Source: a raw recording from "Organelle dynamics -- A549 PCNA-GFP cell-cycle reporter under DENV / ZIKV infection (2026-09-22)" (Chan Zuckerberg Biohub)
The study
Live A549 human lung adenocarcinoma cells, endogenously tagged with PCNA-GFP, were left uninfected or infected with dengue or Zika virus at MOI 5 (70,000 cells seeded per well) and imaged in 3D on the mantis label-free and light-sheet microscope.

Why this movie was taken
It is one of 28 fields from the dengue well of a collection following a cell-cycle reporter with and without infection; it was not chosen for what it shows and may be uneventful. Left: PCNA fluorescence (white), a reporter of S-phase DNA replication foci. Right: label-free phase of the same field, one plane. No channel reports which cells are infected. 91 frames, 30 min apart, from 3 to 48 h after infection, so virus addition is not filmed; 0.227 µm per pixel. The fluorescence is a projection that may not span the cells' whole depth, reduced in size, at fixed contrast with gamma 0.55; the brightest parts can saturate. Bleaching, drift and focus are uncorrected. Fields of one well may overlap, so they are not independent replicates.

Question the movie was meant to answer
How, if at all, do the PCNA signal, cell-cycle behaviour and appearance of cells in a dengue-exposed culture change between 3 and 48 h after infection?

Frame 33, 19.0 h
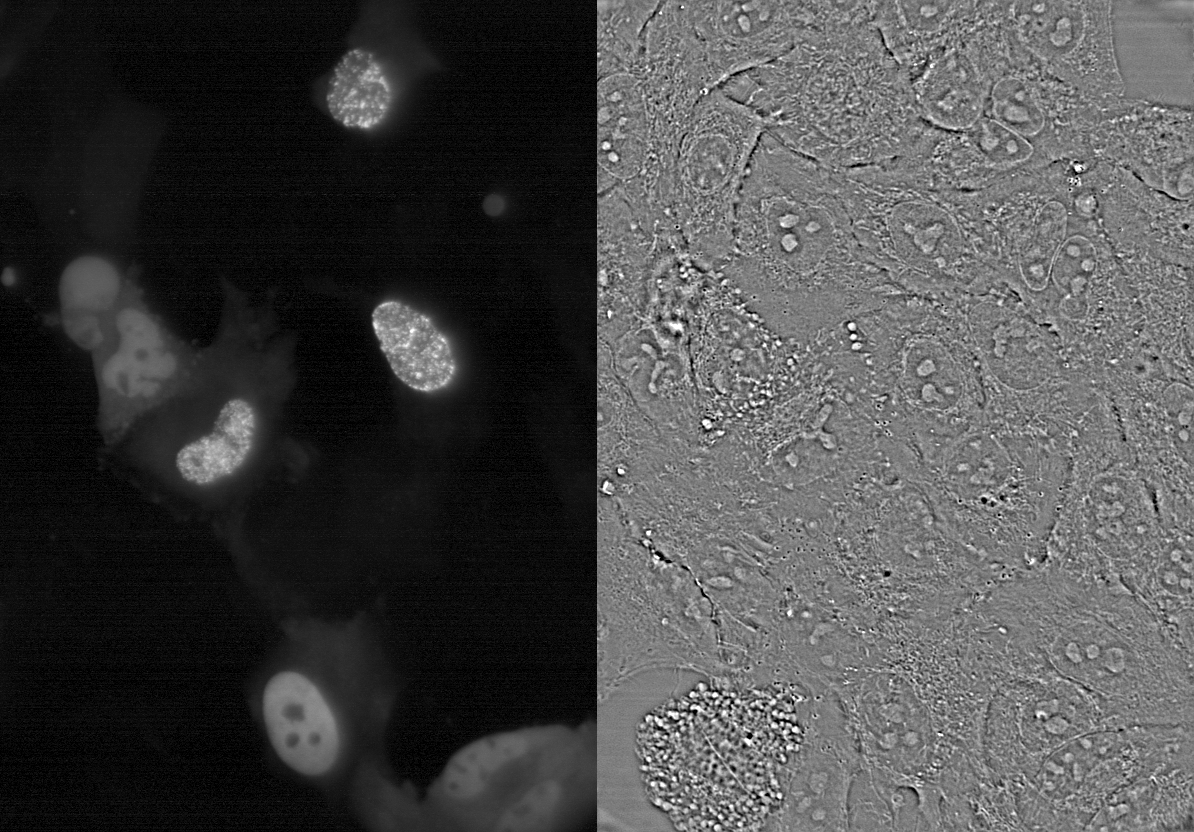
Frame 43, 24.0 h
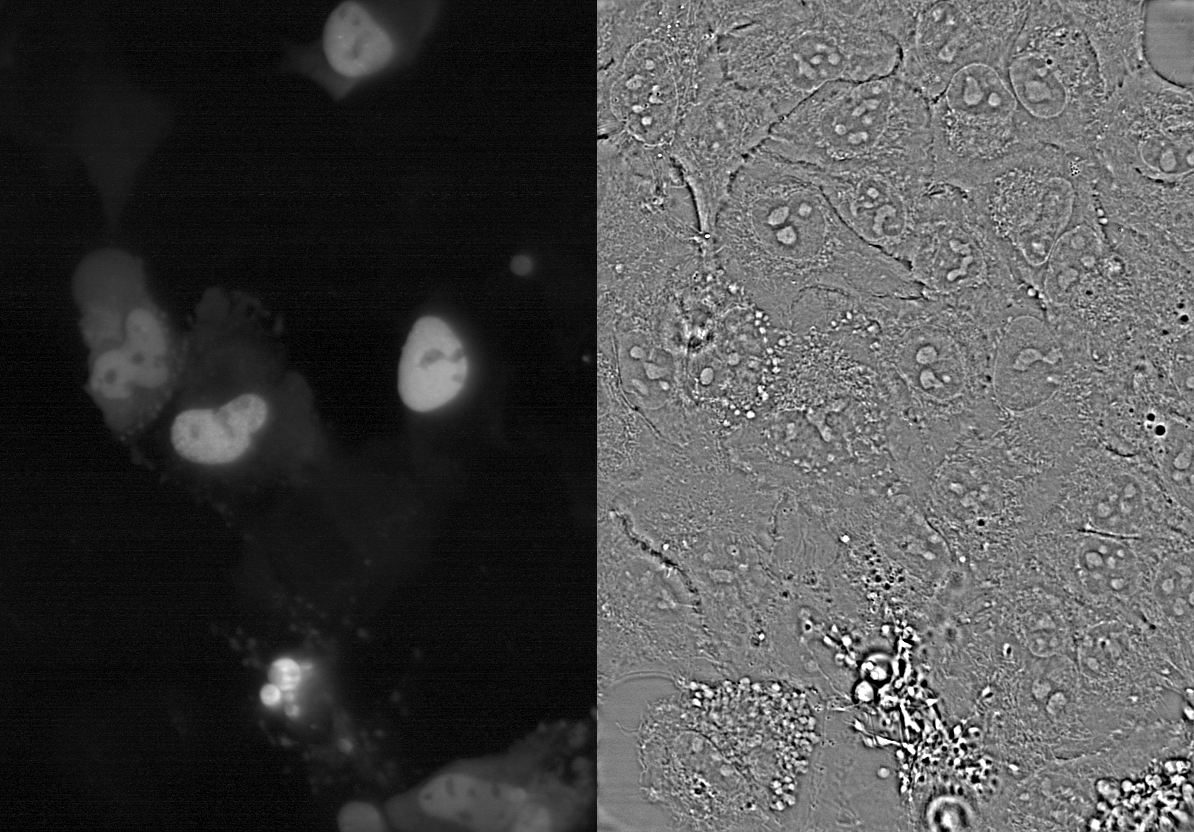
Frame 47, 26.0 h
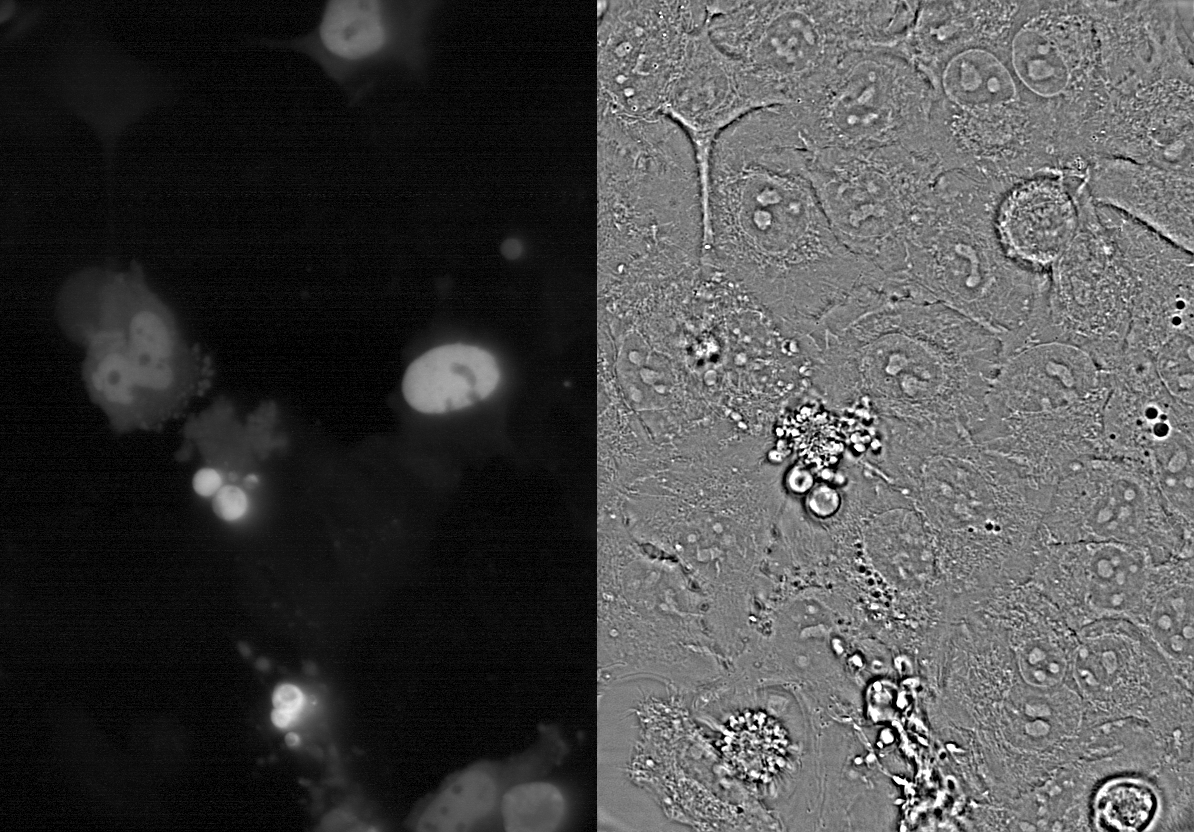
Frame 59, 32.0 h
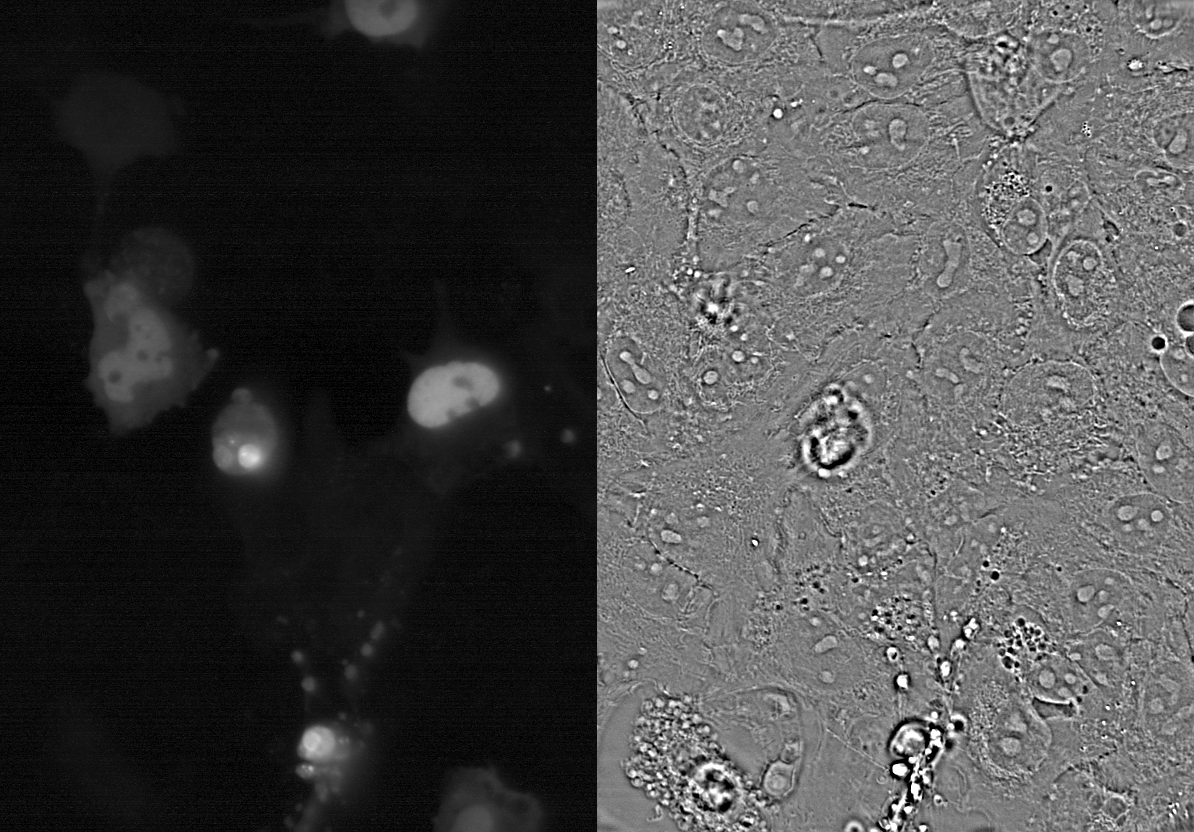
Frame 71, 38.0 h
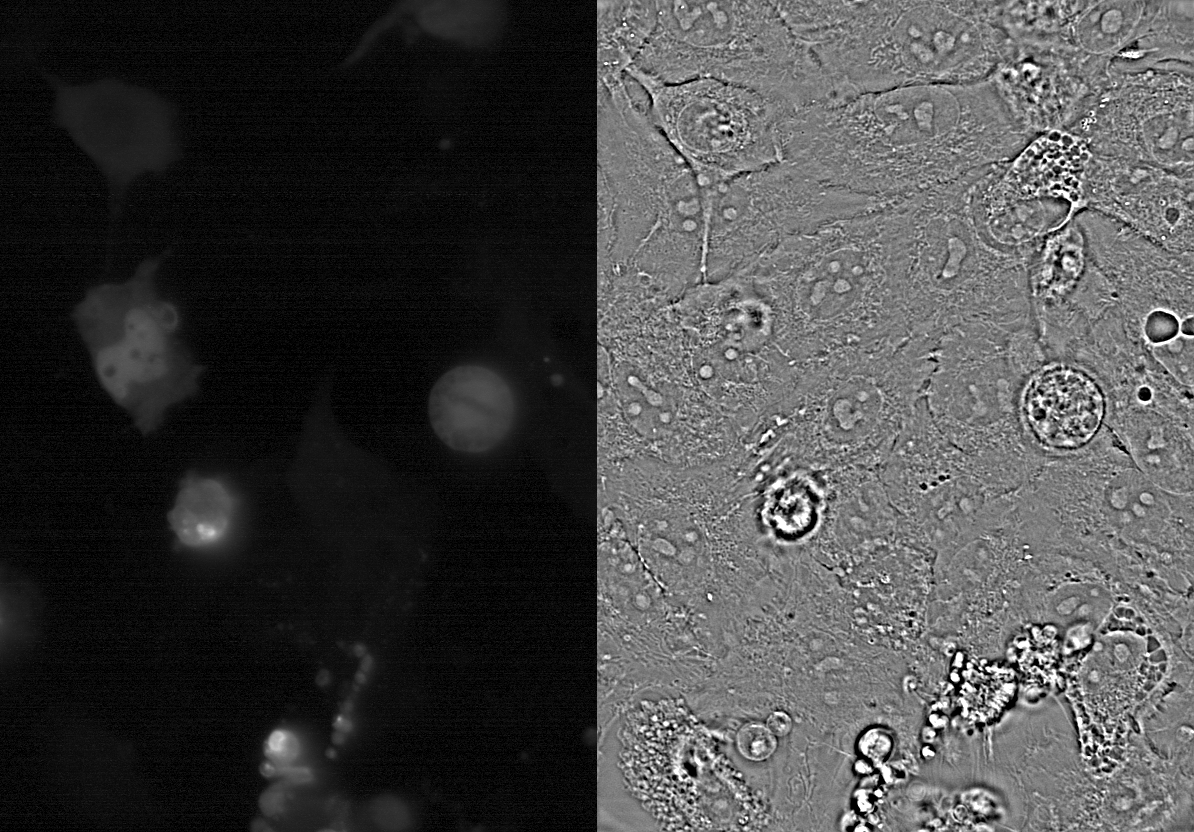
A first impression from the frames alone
Two nuclei that finish S phase at 21-24 h linger in G2, whereas one that finished by 7-8 h did not. The large left nucleus lost its foci by 7-8 h and furrowed by 10.0 h. The central nucleus became even at 24.0 h and did not open its envelope until 37.0 h, about 13 h later. The nucleus above lost most foci by 21.0 h and showed no mitosis for about 11 h while partly in view. In the uninfected nuclei cited in the notes, G2 took about 2-6.5 h. This raises the possibility that the G2/M delay grows with time after exposure and is a reversible checkpoint instead of a block. Accumulated light dose also grows with time and could do the same.

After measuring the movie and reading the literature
Some late dengue-well cells stall before dividing
In a dengue-exposed well, three of four cells that finished copying their DNA after about 13 hours then went 11 hours or more without dividing and the fourth died, whereas 20 of 20 uninfected cells finishing at 20 hours or later divided within 7 hours; whether dengue itself is the cause is untested.

What is missing comes first: nothing here shows which cells were infected, there is one well per condition, and no marker of DNA damage or cyclin was filmed. The cause is therefore untested.

PCNA marks S phase as foci. Loss of foci, then release of PCNA into the whole cell, brackets G2. The reader's observation holds. The central nucleus has coarse late-S foci at 23.5 h, is even at 24.0 h and opens at 37.0 h: 13 h, followed by a metaphase band and two cells at 38.5 h. The nucleus above is even at 21.0 h and stays in interphase at least until 32.0 h, partly cut by the edge; it then shrinks and its PCNA spreads, with no daughters seen. An early nucleus took at most 3.5 h and another 5.5 h.

Uninfected cells give the test. In three fields, 26 of 26 complete G2s lasted 1.5-7.0 h, median 2.5 h. The 20 that began at 20 h or later were no longer. Light dose or culture age alone is thus a poor explanation, provided illumination was equal, which the record implies but does not state.

In the three dengue fields, 6 of 6 early exits reached mitosis in 1.5-5.5 h. Of four later exits, three went 11 h or more without mitosis and one died after 5 h. Two of those three raised the question, so just one new cell, in field 0198, supports it.

Several measurements cut against the reading. Both index cells had S phases of 18 h or more, against 14-17 h in nine uninfected nuclei, so they may be slow cells. The 0198 cell regained fine puncta at 33-36 h and may have re-replicated; its clean interval is at least 17.5 h. A bottom nucleus was even from 3 h until death near 23 h; if that was G2, stalling began early. Five other cells lost foci without a clear late-S pattern and died; they were not counted.

So an abnormal late G2 is seen in few cells; growth with time is not separated from a step; and "reversible" rests on one cell, whose nucleus had shrunk 42 % and whose cytoplasm was full of vacuoles. Projection and contrast are shared with controls and cannot create a 13 h interval.

The nearest paper opened reports the opposite, premature mitosis in Zika-infected neural progenitors (PMC9093132). Virus-induced G2 delay is a known kind (PMC3887112, abstract). What is left is a small, live single-cell case in a dengue-exposed well. Next: blind G2 timing in all 84 fields with an infection marker.

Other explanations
1. Light dose or culture age alone: 20 of 20 uninfected nuclei leaving S at 20 h or later divided within 7 h. The record gives the same timing and layout; equal illumination is presumed. Probability 0.05.
2. Natural spread or slow, large or polyploid cells: for, both index cells had S of 18 h or more against 14-17 h, two uninfected nuclei took 6 and 7 h, and only 3 long cells were found. Against, none over 7 h among 26 uninfected. Probability 0.3.
3. Well or bystander effect (interferon, dying neighbours, medium): not excluded, one well per condition and no infection marker. Probability 0.2.
4. Foci lost within S rather than true G2: excluded for the two index nuclei by coarse late-S foci one frame earlier. It may apply to 5 further dengue-well cells left out of the count (main, kidney-shaped daughter, dead at frame 45; two in 0056; a bright pair in 0198), whose foci faded and which died without division.
5. Focus or projection loss: nucleoli stay sharp and the change takes one frame. Probability 0.02.

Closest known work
Nearest opened: PMC9093132 (keyword passages), Zika in human neural progenitors: DNA damage without Chk1/Chk2 activation, unscheduled CDK1-driven mitotic entry, mitotic catastrophe. Same: a flavivirus disturbs the G2/M boundary. Differs: other virus and cell, fixed or bulk assays, and opposite direction (premature entry). Left as new: single-cell timing of late, long G2 in a dengue-exposed well, in 3 cells.
PMC5180086 (abstract only): Zika causes abnormal mitosis and apoptosis in neural progenitors; no G2 timing in the abstract.
PMC3887112 (abstract only): parvovirus depletes cyclin B1 and blocks mitotic entry; same kind of outcome, DNA virus.
PMC10653888 (abstract only): dengue and Zika induce eIF2alpha phosphorylation peaking at 24 h, translation arrest only with DENV4; a possible cause, no cell-cycle measure in the abstract.
PMC5464964 (abstract only): endogenous PCNA as a cell-cycle reporter; the method.
Three searches naming dengue and the cell cycle found no paper on dengue and G2 duration; open-access titles and abstracts only.

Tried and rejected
Light dose as the sole cause: tested, not supported. First tracker timed out, replaced. Automatic S exits included false positives (0090 tracks 32 and 62), so each counted exit was checked in strips. One uninfected nucleus that left the field after 1.5 h was censored (0189 track 73). My earlier statements that S was essentially normal and that the 0198 cell had a 34.5 h G2 were narrowed. A fourth dengue field could not be opened.

